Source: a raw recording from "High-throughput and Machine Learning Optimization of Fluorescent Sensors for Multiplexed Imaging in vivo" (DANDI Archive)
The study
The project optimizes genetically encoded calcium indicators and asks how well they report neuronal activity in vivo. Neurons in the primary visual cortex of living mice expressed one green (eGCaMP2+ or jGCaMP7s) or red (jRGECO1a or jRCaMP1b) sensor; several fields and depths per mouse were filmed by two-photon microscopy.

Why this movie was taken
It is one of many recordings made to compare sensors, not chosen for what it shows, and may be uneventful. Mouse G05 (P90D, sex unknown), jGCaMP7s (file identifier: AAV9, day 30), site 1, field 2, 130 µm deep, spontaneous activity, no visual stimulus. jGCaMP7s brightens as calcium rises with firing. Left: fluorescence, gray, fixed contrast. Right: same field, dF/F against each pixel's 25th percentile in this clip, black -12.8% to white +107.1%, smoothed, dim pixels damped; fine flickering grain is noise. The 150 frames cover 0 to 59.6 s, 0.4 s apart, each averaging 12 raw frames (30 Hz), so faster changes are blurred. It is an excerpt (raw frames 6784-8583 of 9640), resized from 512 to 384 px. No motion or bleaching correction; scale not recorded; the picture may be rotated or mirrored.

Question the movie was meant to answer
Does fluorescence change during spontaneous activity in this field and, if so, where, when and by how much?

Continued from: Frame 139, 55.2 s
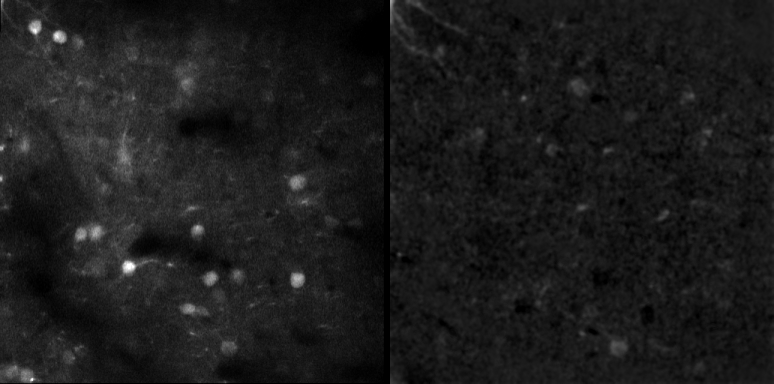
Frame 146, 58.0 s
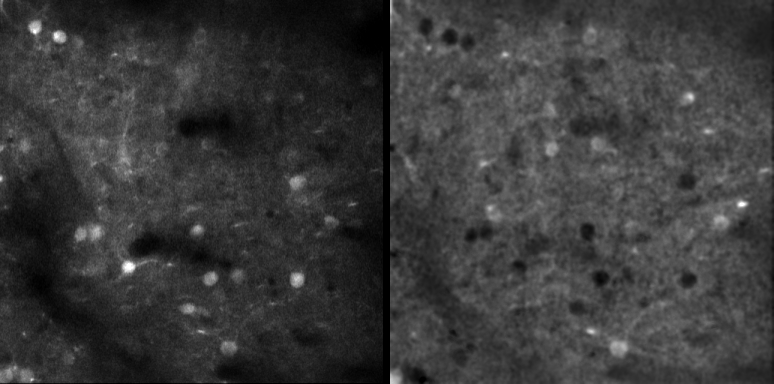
The network falls into a deep trough, with activity confined to small compartments and single somata, before another broad wave arrives. The branching processes around the upper paired cells are still bright at 55.6 s and fade to faint traces by 56.0-56.4 s, a brief event consistent with quick clearance in thin neurites. Neuropil signal is lowest at 57.2 s, about 10% below baseline, then climbs in two steps to 21% by 58.0 s, leaving vessels and many labelled somata dark. Synchronous input is the likeliest cause. Labelled somata have dimmed slowly by now, so bleaching or gradual drift may deepen the trough.

A compact spot near the tissue's side tops the dF/F scale by 56.8 s and stays bright, probably a strong event in an axon or dendrite. A soma beneath the upper vessel stays raised through the trough, favouring its own firing. Beside it, a curved process is active by 56.8 s, before an adjoining soma emerges at 57.6 s; they may belong to one neuron. The lower-tissue soma fades gradually to near its surroundings at 57.2 s, then rises sharply at 58.0 s with process-like extensions, probably a second bout of firing.

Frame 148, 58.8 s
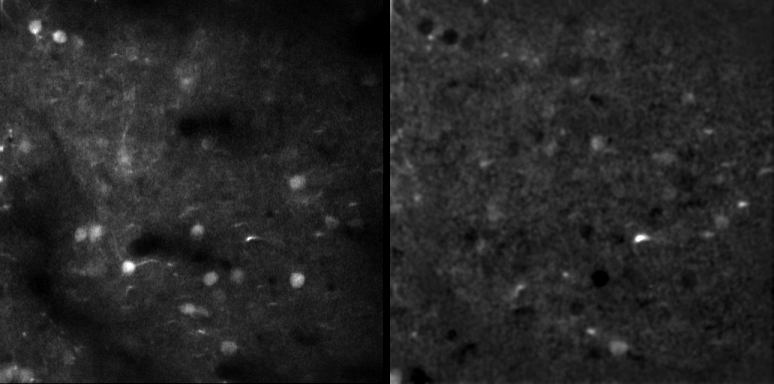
A small neuronal compartment undergoes a strong calcium rise just as the shared input collapses. The compartment, a short curved process beside the end of the lower vessel, is absent at 58.0 s, appears by 58.4 s while the neuropil is still high, and tops the dF/F scale at 58.8 s. It also brightens along its length in raw fluorescence. It is the same process that was active near 28.8, 35.6 and 46.0 s, so this dendrite or axon is bursting repeatedly.

Neuropil calcium stays at about 21% at 58.4 s, then drops to 5% by 58.8 s, one of the fastest falls in the recording. The dim soma by the upper paired cells keeps its contrast, so refocusing is unlikely. The strongly labelled soma below the lower vessel stays deeply dark, a lasting deficit that fits a low resting level, with bleaching or slow drift as alternatives.

Of the two somata beneath the upper vessel, one remains raised, while the other declines modestly after 58.0 s, consistent with calcium clearance. The lower-tissue soma outlasts the wave, favouring its own firing.

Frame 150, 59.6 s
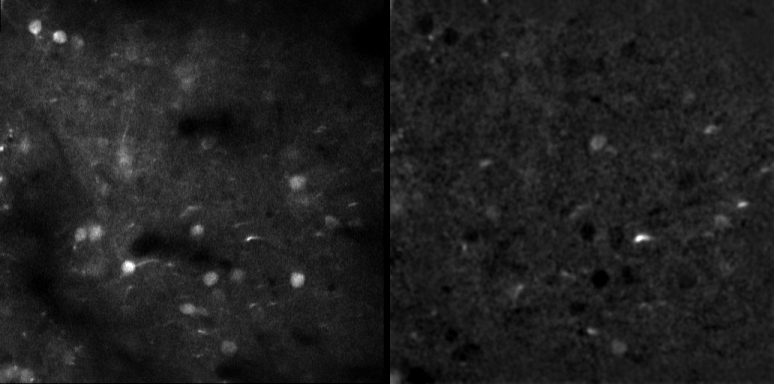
The network ends the clip in a quiet trough, with calcium signals left mainly in a few neurites and somata. Neuropil calcium slips a little further by 59.2 s and stays low at 59.6 s. The curved process beside the lower vessel stays near the top of the dF/F scale, shrinking only slightly. Its persistence without the neuropil indicates a real burst in a dendrite or axon, with slow jGCaMP7s unbinding prolonging the signal. The compact spot near the tissue's side also persists.

The soma beneath the upper vessel remains raised and its outline is clearer at 59.6 s, supporting its own firing, while the lower-tissue soma fades, fitting calcium clearance. A short segment in the upper tissue strengthens at 59.6 s, and another appears above the lower vessel, probably new activity. Several labelled somata stay below baseline. They have dimmed slowly and roughly evenly across their width, which looks more like bleaching or a falling calcium level than a sudden loss of focus, although slow drift cannot be excluded.

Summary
In mouse visual cortex, firing admits calcium into neurons, jGCaMP7s brightens, and pumps and buffers then clear it. Without visual stimulation, this field combined irregular, field-wide neuropil waves with sparse, staggered events in single cells and neurites. The neuropil, probably summed axons and dendrites, was raised at 0-0.4, 3.6, 9.6, 12.4-13.2, 14.8-18.0, 24.0, 27.2, 30.8, 33.6, 36.0, 41.2, 50.0-51.2, 54.0 and 58.0 s, with quiet troughs between. Somata kept their own timing. The cell beside the upper vessel started bright and faded by 8.4 s. One cell of a labelled pair and the soma below it were active around 14.8-24 s. A cell at the upper vessel's end rose at 35.2-35.6 s, with the neuropil, and faded over several seconds. Neurites produced some of the strongest events, near 20.4, 24.8, 44.8 and 58.8 s. Inactive labelled somata and the vessels kept their contrast and outline through the waves, so the waves are best read as activity and not as focus shifts.

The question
Yes. Fluorescence clearly changes during spontaneous activity. Local events in somata and neurites reach or exceed about 100% dF/F and last a few seconds; three somatic transients halved in about 2-3 s. The best evidence is the labelled-pair cell and the soma below it at 18.8 s, bright while neuropil is near baseline, the segment from 44.8 s, and the curved process at 58.8-59.6 s. Neuropil rises span the whole field almost in step. They reach about 40% at 15.6-16.0 s, 30-34% at 0, 9.6, 30.8 and 36.0 s, and 11-25% at the later or smaller waves. Neuropil often halves within 0.4-0.8 s, faster than somata. Transients are known to be more rapid in small structures (PMC10060165), but the sensor's own decay sets a limit, so the speed is not fully explained. Labelled somata dim by 10-20% from about 44 s; bleaching, slow drift or lower calcium may contribute to the darker late troughs.

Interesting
1. Many strongly labelled somata look dark during waves. They gain about the same absolute light as the tissue around them, as expected from out-of-focus neuropil contamination (PMC5823956), which is a small fraction of a high baseline. Darkness alone therefore does not show silence or failed response. After allowing for this, most have no clear transient, while one labelled-pair cell and one below the lower vessel did respond. Confidence in the contamination is high; whether excess sensor also blunts signals is untested. Paired electrophysiology across expression levels would test it.

2. A compact spot and a nearby segment rose together near 20 and 24.4 s and decayed together, while a third spot followed its own course. The pair may be one axon or dendrite crossing the plane. Confidence is moderate. Volumetric imaging with a sparse structural label could trace the connection.

3. Some sites fire repeatedly. The curved process beside the lower vessel brightened at 28.8, 35.6, 46.0 and 58.8 s, and the soma beneath the upper vessel at 0, 33.6 and 57.6-59.6 s, each time at the same position while the vessel's length was unchanged. Repeated activity of one process and one cell is therefore likely, with moderate confidence. A calcium-insensitive red reference, with locomotion and pupil tracking, would confirm this and relate the waves to arousal.

